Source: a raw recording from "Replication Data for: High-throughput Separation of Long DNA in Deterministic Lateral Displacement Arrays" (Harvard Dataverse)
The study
The authors push stained, purified DNA by pressure through PDMS micropillar arrays designed to move larger objects sideways, and record its lateral position at inlet and outlet for different DNA lengths, concentrations and flow speeds. There are no cells; transport is passive.

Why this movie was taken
It is one of a collection varying pressure and lambda concentration against a fixed short-DNA background. Here, lambda DNA (48.5 kbp, 117 µg/mL) is mixed with a 0.25-10 kbp ladder (100 µg/mL) in 1x TE plus Pluronic, at 50 mbar (about 340 µm/s in the gaps). Sample enters along one side beside DNA-free buffer. Two grey panels show the same outlet region simultaneously: left, lambda (YOYO-1); right, ladder (YOYO-3). Sides, dyes and right-to-left flow are inferred; panels are unregistered and bleed-through is uncorrected. Pillars are unstained (pitch about 18 µm, gaps 2.8 µm). Widefield, 10x, 1.6 µm/pixel; 220 consecutive frames 51.7 ms apart, 50 ms exposure, 24.27-35.60 s of a 60 s recording; flow start unknown. Moving DNA is blurred and apparent pattern motion may be aliased. Contrast is fixed per panel (gamma 0.7), so panel brightness cannot be compared.

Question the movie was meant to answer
How are the long and short DNA each distributed across the array outlet at this concentration and pressure, and does this vary over time?

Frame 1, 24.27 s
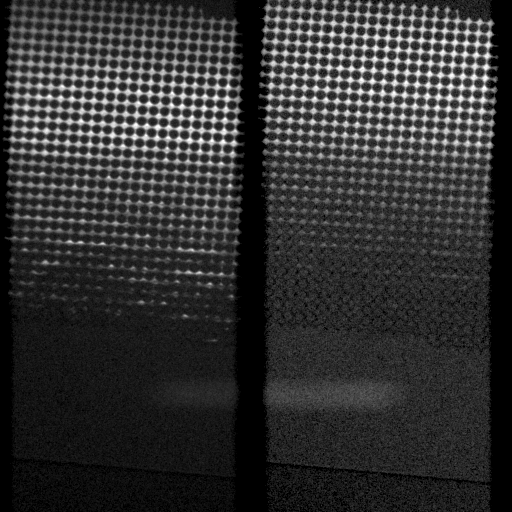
This is a passive separation of purified DNA, with no cells. Pressure drives lambda DNA (YOYO-1) and a short ladder (YOYO-3) together through an array of pillars. In deterministic lateral displacement, coils that are small relative to the critical size follow the streamlines and stay in their lane, whereas larger ones are bumped by successive pillars and drift sideways. Lambda should be near or somewhat above its overlap concentration (about 100 µg/mL in a saltier buffer, PMC10893274), so its coils probably interpenetrate, and shear in the gaps probably stretches them. The movie tests where each DNA leaves the array, and whether that position is steady.

Sorting is already established, though incomplete. The ladder is concentrated toward one side of the array, falls to about a third of its peak by midway and nears background about two-thirds across. Lambda is relatively depleted at that side, peaks about ten rows in, only a few rows beyond the ladder's peak, and reaches much further toward the opposite margin. There it breaks into discrete streaks along single lanes. Some span several pillars, more than one lambda molecule would cover by its length plus its travel in one exposure, so they probably contain several molecules, perhaps entangled. Faint ladder-panel streaks at similar depth could be lambda bleed-through. One frame cannot show whether these distributions fluctuate.

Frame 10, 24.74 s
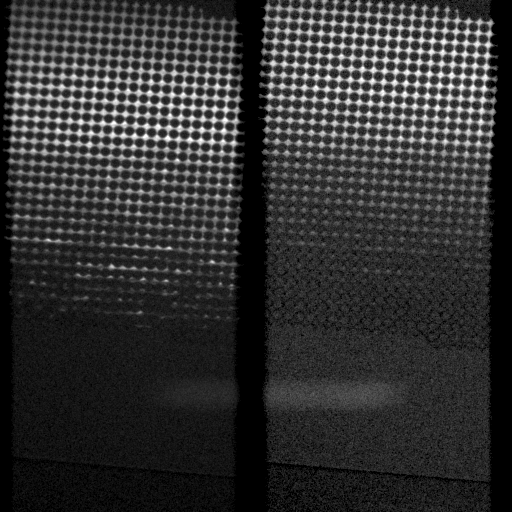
The sorting holds steady while lambda in the outer lanes travels in coherent packets. Two bright streaks beyond the main lambda band keep most of their length, several pillars each, as they advance about five or six pillars along their own lanes. That is roughly 200 µm/s, below the quoted gap speed as expected if DNA slows in the wider spaces between gaps, and the direction supports the inferred flow. Unless retained, single molecules in these gradients would be expected to spread apart; that these packets mostly do not suggests many lambda molecules carried together, perhaps entangled, though an uneven supply from upstream could also produce them. One faint ladder-panel streak keeps pace at the matching position, through bleed-through, dye exchange or short DNA carried along.

A lone lambda body also runs right at the DNA-free margin, outside the streaky fringe. It travels beside a last, partial row of pillars at roughly 200 µm/s, slips past the end of that row, and is then drawn into a thin streak moving near 400 µm/s. The sidewall therefore probably sets its own local flow. The lambda peak and the ladder's fade-out stay in place, so the variation over this half second is confined to lambda's sparse outer edge.

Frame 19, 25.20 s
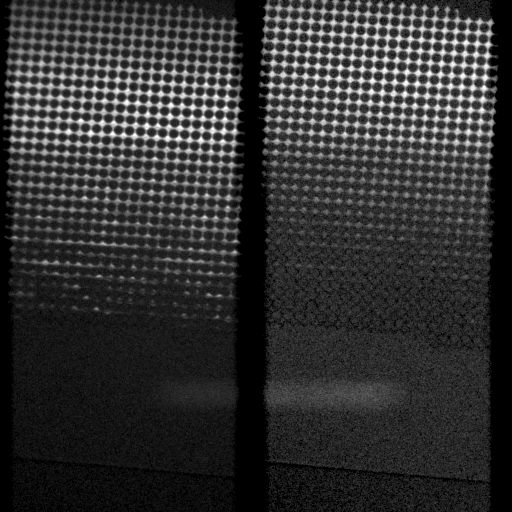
Lambda keeps arriving at its sparse outer edge in separate packets on top of a steady sorted flow. The two streaks followed earlier advance roughly another four to five pillars downstream, about 160-200 µm/s. The one in the inner of these lanes keeps most of its length; the other becomes patchier. In the lane just inward of the brighter streak, another packet enters and now extends over at least six pillars to the upstream edge of view.

None of these packets visibly changes row, as expected for large objects bumped along a pillar row. Fainter lambda does: thin links between neighbouring lanes stay beside one post for about half a second while their DNA moves toward the ladder side, which is how coils following the streamlines should cross. Successive packets with gaps suggest an intermittent supply, probably entangled lambda or uneven delivery upstream; the movie cannot yet choose between them.

At the margin, the fast thin streak leaves downstream at about 430 µm/s. The new packet has no clear ladder-panel counterpart. Lambda's peak and the ladder's fade-out remain in place, so the fluctuations have not shifted the main bands.

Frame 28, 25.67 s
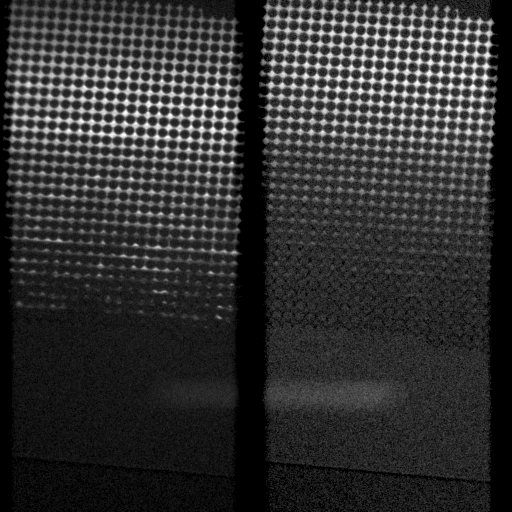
Lambda's outer edge now carries compact objects as well as long packets. One bright body close to the DNA-free margin advances about five pillars along its lane in 0.47 s (roughly 190 µm/s) without changing row. It stays bright and short, alternating between a single spot and a pair of lobes spanning one to two pillars. Passage from a wide space through a narrow gap could stretch it and let it recoil, but motion during the exposure, about half a pitch, could produce the same alternation.

Unlike the long streaks, this object is short enough for one extended lambda molecule. Its brightness relative to its neighbours makes a small cluster plausible too, though partial overlap in the gaps could contribute. Fresh bright spots enter the outermost lanes at the upstream edge while a weaker stretch moves off downstream, so supply there remains intermittent. Lambda's peak and the ladder's fade-out hold their positions.

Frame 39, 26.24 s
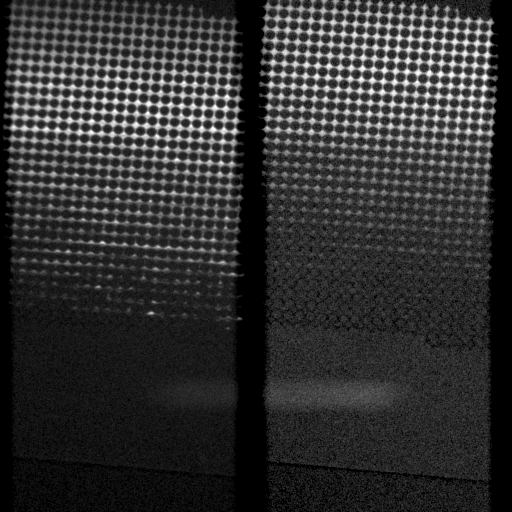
The bright spots that had just entered at the upstream edge now cross nearly a third of the view as two compact lambda bodies in adjacent outermost lanes. They advance about six pillars in 0.57 s, close to 200 µm/s, nearly level with each other. Each stays in its row, and by the end the outer one is compact and brighter. Travelling abreast could mean that one pulse of lambda fed both lanes, or that a larger cluster was divided upstream. A strand still bridging the pillars would probably snag, and neither body visibly pauses, so separate bodies seem more likely.

The earlier compact body also keeps its lane for another five to six pillars, looking less prominent as it goes. Behind the departing packets, the outermost lanes dim downstream while new lambda enters upstream, so delivery remains intermittent. Further inward, a long streak moves downstream with a faint ladder-panel counterpart, whose origin remains unresolved. Lambda's peak and the ladder's fade-out show no clear sideways shift.

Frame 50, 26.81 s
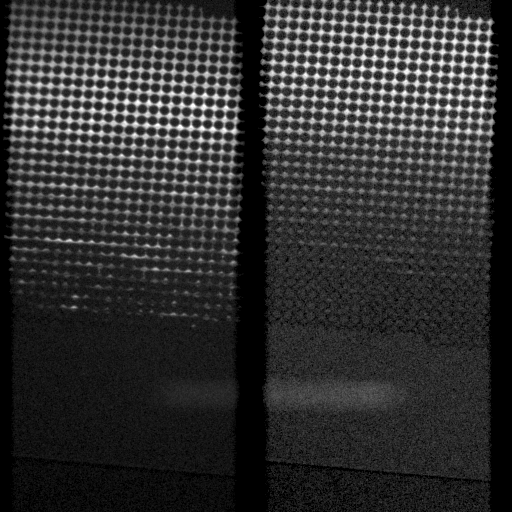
The two compact lambda bodies stay abreast in neighbouring outer lanes for about seven more pillars (roughly 220 µm/s), so neither is measurably held up by the posts. Each alternates between a compact spot and paired lobes, as the earlier single body did, with stretching and motion blur still both possible. Behind them, in the outer body's lane, a longer packet enters and advances about five pillars, continuing the intermittent supply.

Further inward, several long lambda streaks have faint ladder-panel counterparts at matching positions. The compact bodies do too once the ladder panel is averaged along their paths, at a similar small fraction of their lambda signal. A similar fraction in long and compact bodies is what bleed-through would give, though exchanged dye could do the same; it gives no sign that packets carry extra short DNA.

On the lambda-poor side, a bright compact spot travels along a single lane at only about 100-120 µm/s, half the speed of its surroundings. It is probably a lambda cluster that was not displaced, dragging along the pillars, which shows that sorting is not purely by size.

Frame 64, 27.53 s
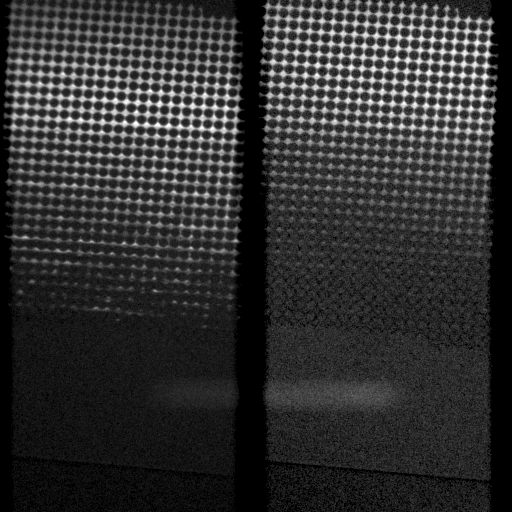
The sparse outer fringe of lambda turns over while the sorted bands stay put. The two compact bodies leave downstream, still in their own lanes and nearly abreast. The longer packet behind them advances about seven pillars (roughly 175 µm/s). Its outline fluctuates between compact and patchy, but its total signal and its length do not steadily change, so its molecules show no sign of drifting apart over this stretch. A fresh compact body enters a few rows further in and covers about four pillars in the last 0.36 s, close to 200 µm/s.

Further inward, the brightest long streak largely runs out of view and its lane dims, while its neighbour persists and moves about seven pillars. As these bright packets leave or weaken, the ladder-panel streaks become hard to see. The two signals therefore travel together, as bleed-through would, though dye exchange and carried short DNA remain possible. The intermittent supply has not visibly shifted lambda's peak or the ladder's fade-out.

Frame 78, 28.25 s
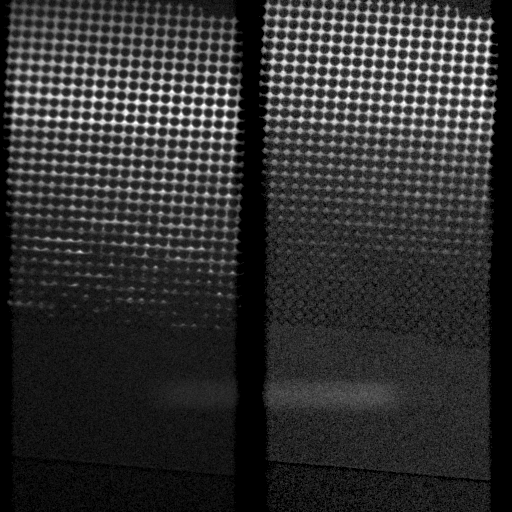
Lambda's outer edge keeps turning over. The long packet in the outer body's lane advances about seven or eight pillars (roughly 190 µm/s) and reaches the downstream edge with a bright core still three to four pillars long, so its molecules stay together across the whole view. The compact body a few rows further in moves similarly and stays in its row.

A new bright lambda spot enters even closer to the DNA-free margin, advances only about five pillars in 0.6 s (roughly 150 µm/s), and becomes a dimmer chain of lobes. It may be a loosely held cluster drawn out in slower flow near the array's edge, though following molecules could lengthen the chain.

Further inward, two neighbouring long streaks end abruptly, leaving dim stretches behind them, while other lambda streaks arrive. Faint ladder-panel streaks reappear at roughly matching positions. The slow cluster on the lambda-poor side continues along its lane at about 100 µm/s. The main bands hold their places.

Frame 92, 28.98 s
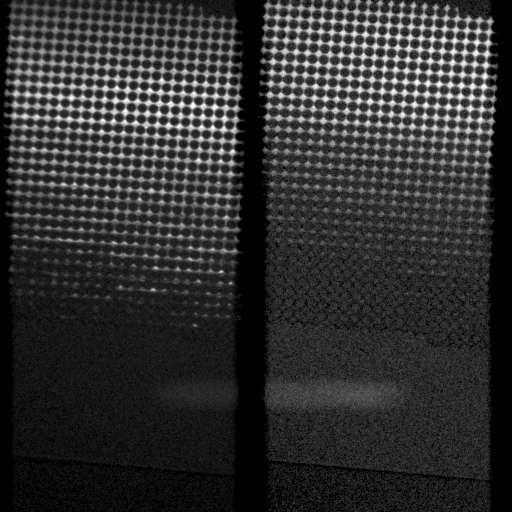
Lambda's outer fringe empties and refills within 0.73 s while the sorted bands hold, so the upstream supply, not the sorting position, is what visibly fluctuates. The inner long streak drains off the downstream edge, leaving a dim stretch, and the compact body a few rows further out exits at about 190 µm/s, short and bright to the end. Behind them, two long packets enter in separate outer lanes, leaving the fringe dense upstream and sparse downstream. The inner one has a faint ladder-panel counterpart, still ambiguous.

Next to the DNA-free margin, the first spot's leading part speeds up to about 260 µm/s after its slow start, while a fresh lambda spot enters behind it and covers only three to four pillars in nearly 0.5 s, about 100-140 µm/s. It stays compact, so slower travel there does not always draw clusters out. That fits slower flow near the upstream edge, though contact with the posts could also delay it.

On the lambda-poor side, the slow bright cluster seen earlier now reaches the outlet end of its lane. It has crossed the whole view in about 3.4 s at roughly 100 µm/s, under half the speed of nearby DNA, so it probably drags against the pillars.

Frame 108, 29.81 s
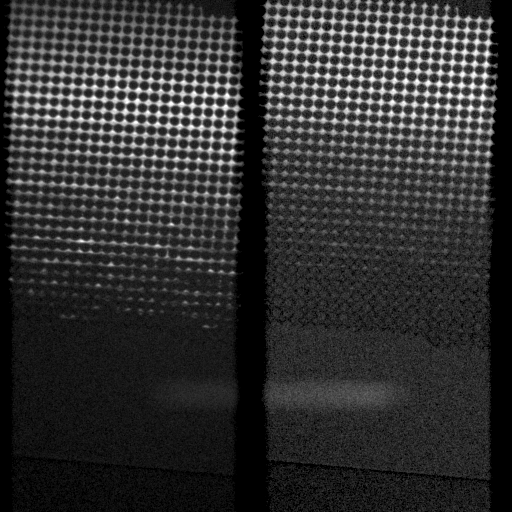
The array's outer margin sets a local transport speed for lambda. The compact body next to the DNA-free margin, crawling at about 100-140 µm/s when it entered, speeds up after a few pillars to roughly 250-300 µm/s and covers about eleven pillars overall, ending as paired lobes in its own lane. A second body then enters the same lane and crawls at about 120 µm/s over the same upstream stretch. That favours local flow over post contact. The outermost pillar row ends close to where the body accelerates, so fluid from the wall side is probably redirected into this lane; uncorrected sidewalls are known to alter transport where the side pillars stop (PMC7770818).

Further inward, a bright body advances about ten pillars (roughly 215 µm/s) without changing row. Another brightens in an inner lane, with a faint ladder-panel counterpart of unresolved origin. A lambda strand bridging two lanes stays beside one post for about half a second while creeping toward the ladder side. It is probably crossing rather than stuck: only about a fiftieth of a lane's flow should pass each such gap, so crossings ought to be slow.

Lambda refills the downstream fringe, while the main bands hold.

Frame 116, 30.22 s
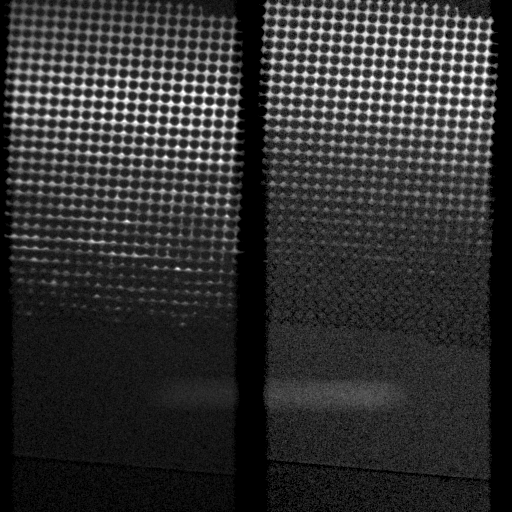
A lambda body in the margin lane comes apart as it nears the end of the outermost pillar row. Until about 29.9 s it crawls as one two-lobed body; then a faint leading strand pulls ahead at roughly 430 µm/s while the bright remainder continues at about 95 µm/s. The front may have reached the faster stream that enters beyond the row's end while the rear was still in slow fluid, though a separate faint molecule overtaking it would look similar. Ahead of them, the earlier body's front keeps about 300 µm/s and leaves by 30.1 s, followed by a trailing piece at about 230 µm/s, so it too had separated.

The strand bridging two outer lanes stays beside the same post through 30.22 s while packets pass, and its signal moves gradually toward the ladder side. This is the direction in which fluid leaks between rows, so the strand is probably crossing slowly rather than snagged. A fainter link nearby moves the same way.

The free lambda keeps travelling: a compact inner body and the long packets advance four to five pillars in 0.41 s, about 180-210 µm/s, without visibly changing row. One long packet again has a ladder-panel counterpart of unresolved origin. The main bands hold.

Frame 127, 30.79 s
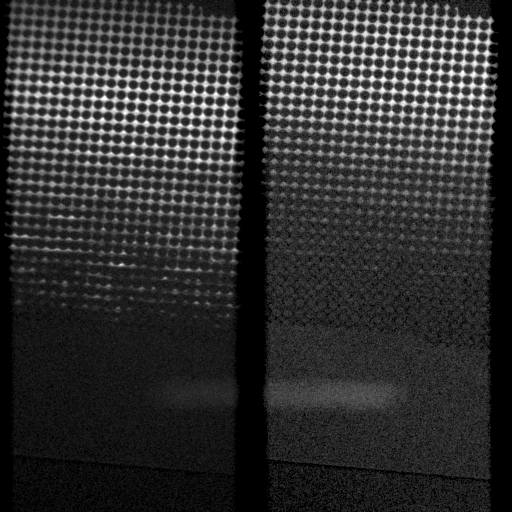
Lambda delivery to the outer lanes is still intermittent, while slow crossings between lanes become more noticeable between the packets. Behind two long streaks draining downstream, the lanes are dim along their length, yet short links join neighbouring lanes at several posts. Each link keeps its place along the row for a few tenths of a second to about a second while its lambda moves sideways toward the ladder side, at roughly a tenth of the speed along the lanes. These are therefore mostly separate coils following the streamlines through the gaps between pillars, with new crossings beginning at other posts.

A compact outer body keeps its row for five to six pillars (about 180 µm/s), and a short inner streak covers slightly more. Both have faint ladder-panel counterparts, as the compact bodies followed earlier did.

At the margin, the faint strand that pulled ahead runs off downstream, and the slow body behind it now reaches roughly 200 µm/s past the end of the outermost row, repeating the earlier acceleration and supporting a local flow effect. Lambda's peak and the ladder's fade-out hold.

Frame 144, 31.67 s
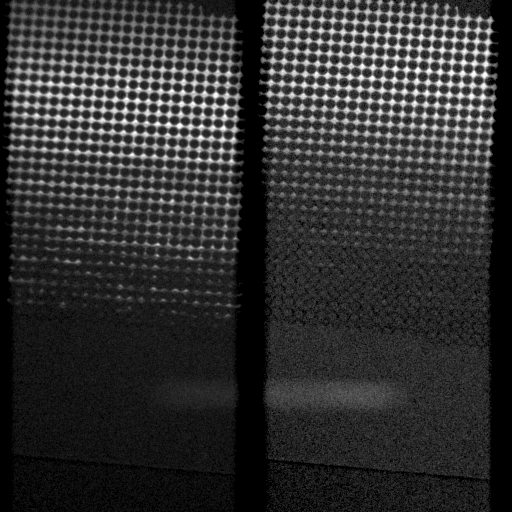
Lambda keeps slipping between neighbouring lanes in a band just outside the main peak, even though free packets beside it could travel about ten pillars in this interval. The links are commonest in the upstream half of the view and are renewed there. Each stays beside its own post for about half a second as its lambda moves toward the ladder side, so the patch is a succession of slow crossings. Lane-keeping here is therefore imperfect: much of this lambda behaves like small coils that follow the streamlines.

One compact body just outside the main band crawls at about 105 µm/s in its lane, half the speed of its neighbours. It probably rides the slow fluid close to the pillars, although brief contacts with them are possible.

The inner long streaks drain away and their lanes dim downstream. The compact outer body advances about two pillars in 0.15 s (roughly 200 µm/s) before it is lost, while one neighbouring lane remains supplied with streaks. Closer to the DNA-free margin, new lambda packets enter two lanes, one extending over about eight pillars, without clear ladder-panel counterparts. Lambda's peak and the ladder's fade-out show no clear sideways shift.

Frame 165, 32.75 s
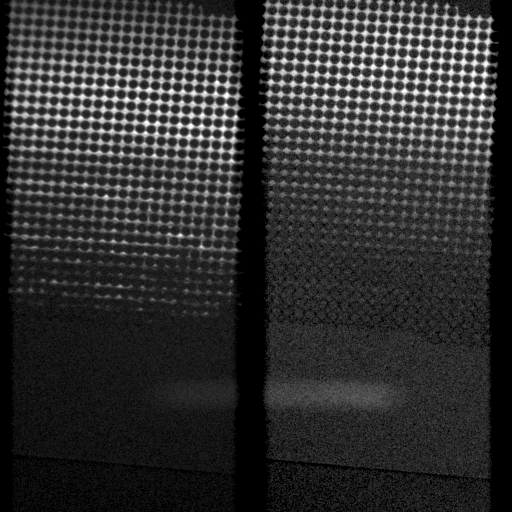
Lambda is refilling the inner part of the fringe while strands cross repeatedly between lanes. One link just outside the main band shows at the same post from before 31.8 to beyond 32.24 s, long enough for free DNA to travel four or five pillars. Its signal is a series of strands, each moving toward the ladder side, so the persistence comes from successive slow crossings at one gap rather than from one snagged molecule.

Near it, the body that had been crawling speeds up to about 215 µm/s and draws out to two or three pillars. This happens well away from the margin, so it probably moved from slow fluid near the pillars into the middle of its lane.

The lanes that had dimmed now carry a thin, nearly continuous train of lambda across much of the view, followed by a brighter compact body with a faint ladder-panel counterpart of unresolved origin. Closer to the DNA-free margin, the long packet advances about six to seven pillars by 32.24 s and more lambda follows. Lambda's peak and the ladder's fade-out hold, so supply and lane crossing alter the fringe without visibly moving the sorted bands.

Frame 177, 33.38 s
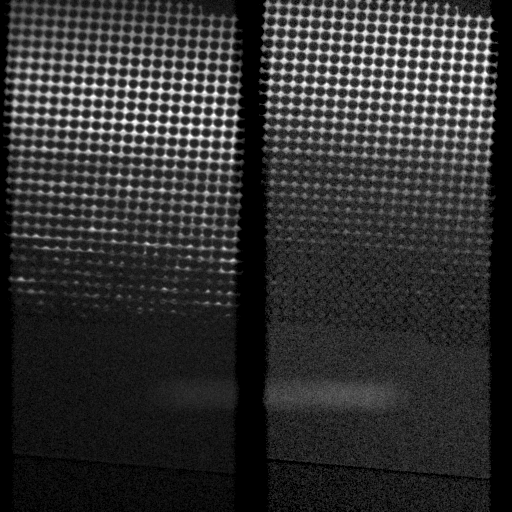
Lambda's outer fringe is being resupplied lane by lane while its long packets stay intact. The thin train just outside the main band now has a clear trailing end in one lane. That packet keeps a length of about six or seven pillars as it moves roughly seven pillars in 0.63 s (about 200 µm/s), leaving a dim stretch behind. This again argues for molecules travelling together, perhaps entangled, though a pulse from upstream could look similar over so short a distance. The bright body one or two rows inward travels at about the same speed, keeps its row and stays about twice as bright as its lane's usual level, now some three pillars long, so it too holds together.

Nearer the DNA-free margin, an earlier packet drains downstream while new lambda enters several lanes almost together, which points to an upstream pulse reaching several rows. Links between lanes persist upstream, most of them slow crossings toward the ladder side like those seen before. Lambda's peak and the ladder's fade-out hold.

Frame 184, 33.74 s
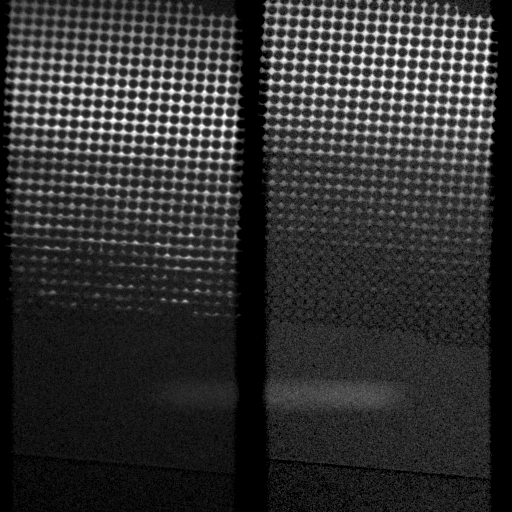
Lambda is again reaching several outer lanes together, and its speed differs between lanes. Two long packets, now about six pillars each, advance abreast from the upstream edge by four to five pillars in 0.36 s (roughly 200-250 µm/s), as if one upstream pulse fed both rows. Nearest the DNA-free margin, a new streak extends inward only about two pillars (roughly 110 µm/s), matching the slow upstream stretch seen for earlier margin bodies and supporting a local flow effect.

The packet with a clear trailing end drains downstream, but that end moves only about two pillars (near 100 µm/s), so my earlier 200 µm/s does not hold throughout. Contact with posts, or stragglers in slow fluid beside the pillars, could explain this. New links join lanes just behind it, further downstream than the previous ones. They are separate crossings beginning at their own posts, because each link holds its place along the row while its lambda moves toward the ladder side. Lambda's peak and the ladder's fade-out hold.

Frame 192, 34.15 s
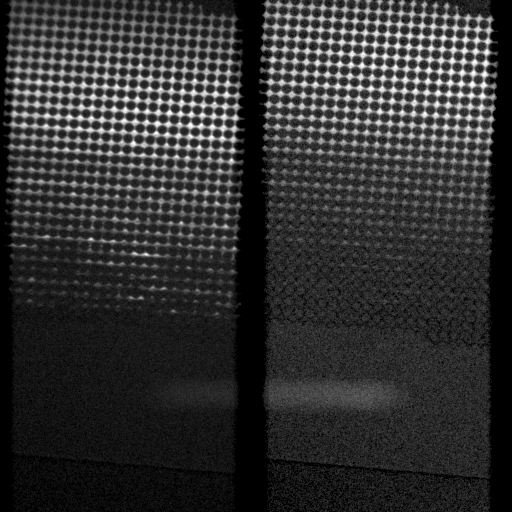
Lambda in the outer fringe is draining behind one upstream pulse, and each lane carries it at its own pace. Of the two packets that entered abreast, the inner one moves three to four pillars (roughly 150 µm/s) and the outer one five to six (near 230 µm/s), so they are no longer level, and both leave dim lanes behind them. The inner one has gathered into a bright core about three pillars long, its rear closing up on a slower front. Its molecules may be bunching, though blur or uneven loading could look similar. Both have faint ladder-panel counterparts, still of unresolved origin.

The streak just outside the main band travels at roughly 190 µm/s. In the next lane, the trailing end seen earlier covers only two to three pillars (about 125 µm/s), so its slow exit persists. Nearer the DNA-free margin, a short packet moves at about 140-180 µm/s and shortens to one or two lobes, staying in its row.

Links between lanes remain at their posts while neighbouring packets pass, as expected for slow crossings through the gaps, where little of the flow goes. The main bands hold.

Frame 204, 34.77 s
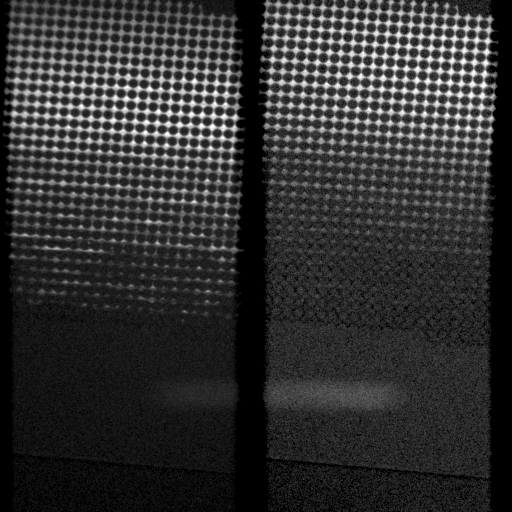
A lambda packet just outside the main band is now coming apart along its lane. Its bright core, about three pillars long at the start, becomes a streak between five and six pillars long as its front advances about eight pillars (roughly 230 µm/s) and its rear only about five (near 160 µm/s). The earlier bunching was therefore short-lived. Loosely entangled lambda drawn out by uneven flow around the posts could spread like this, with stragglers lengthening the tail. Its ladder-panel counterpart is no longer clear, perhaps because the signal is now spread too thinly.

Nearer the DNA-free margin, a short packet keeps its row for about eight pillars, while another dims within its row. In the margin lane, one spot seems to advance only about three pillars, consistent with slow local flow there. Behind the spreading packet, short links between lanes reappear in dim rows; most such links are lambda crossing slowly toward the ladder side. Lambda's peak and the ladder's fade-out hold.

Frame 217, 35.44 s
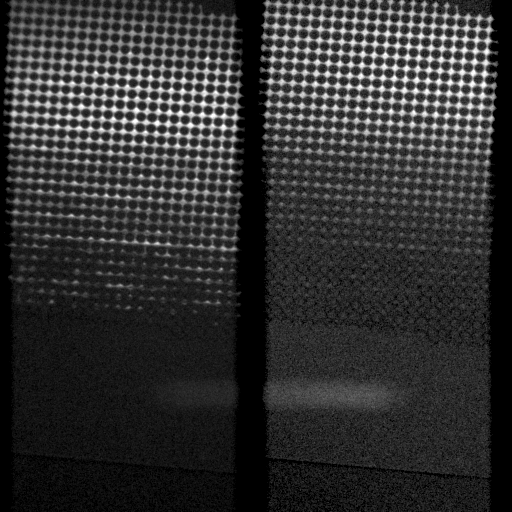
Lambda is reloading the lane just outside its main band while the packets ahead drain away. A nearly continuous lambda train there lengthens from about seven to eleven pillars and still reaches the upstream edge, so supply has outlasted any single compact body. Its faint ladder-panel counterpart is still of unresolved origin. In the next lane, the earlier packet's tail retreats about five pillars (near 140 µm/s), again slower than most bodies, leaving mainly weak remnants.

Nearer the DNA-free margin, one body keeps its row for about eight pillars (roughly 220 µm/s) and changes from compact to a short two- or three-lobed streak. Loosely associated molecules may be drawing apart, though blur could mimic this. Other short packets enter nearby lanes, and links upstream continue to carry lambda slowly toward the ladder side. On the lambda-poor side, another bright cluster enters by about 35.0 s and moves at only about 100 µm/s, as the first one did, so these undisplaced clusters are both slow.

Lambda's peak and the ladder's fade-out hold. Over this recording, partial sorting is visibly stable; the fluctuation lies in lambda's packet-fed outer fringe.

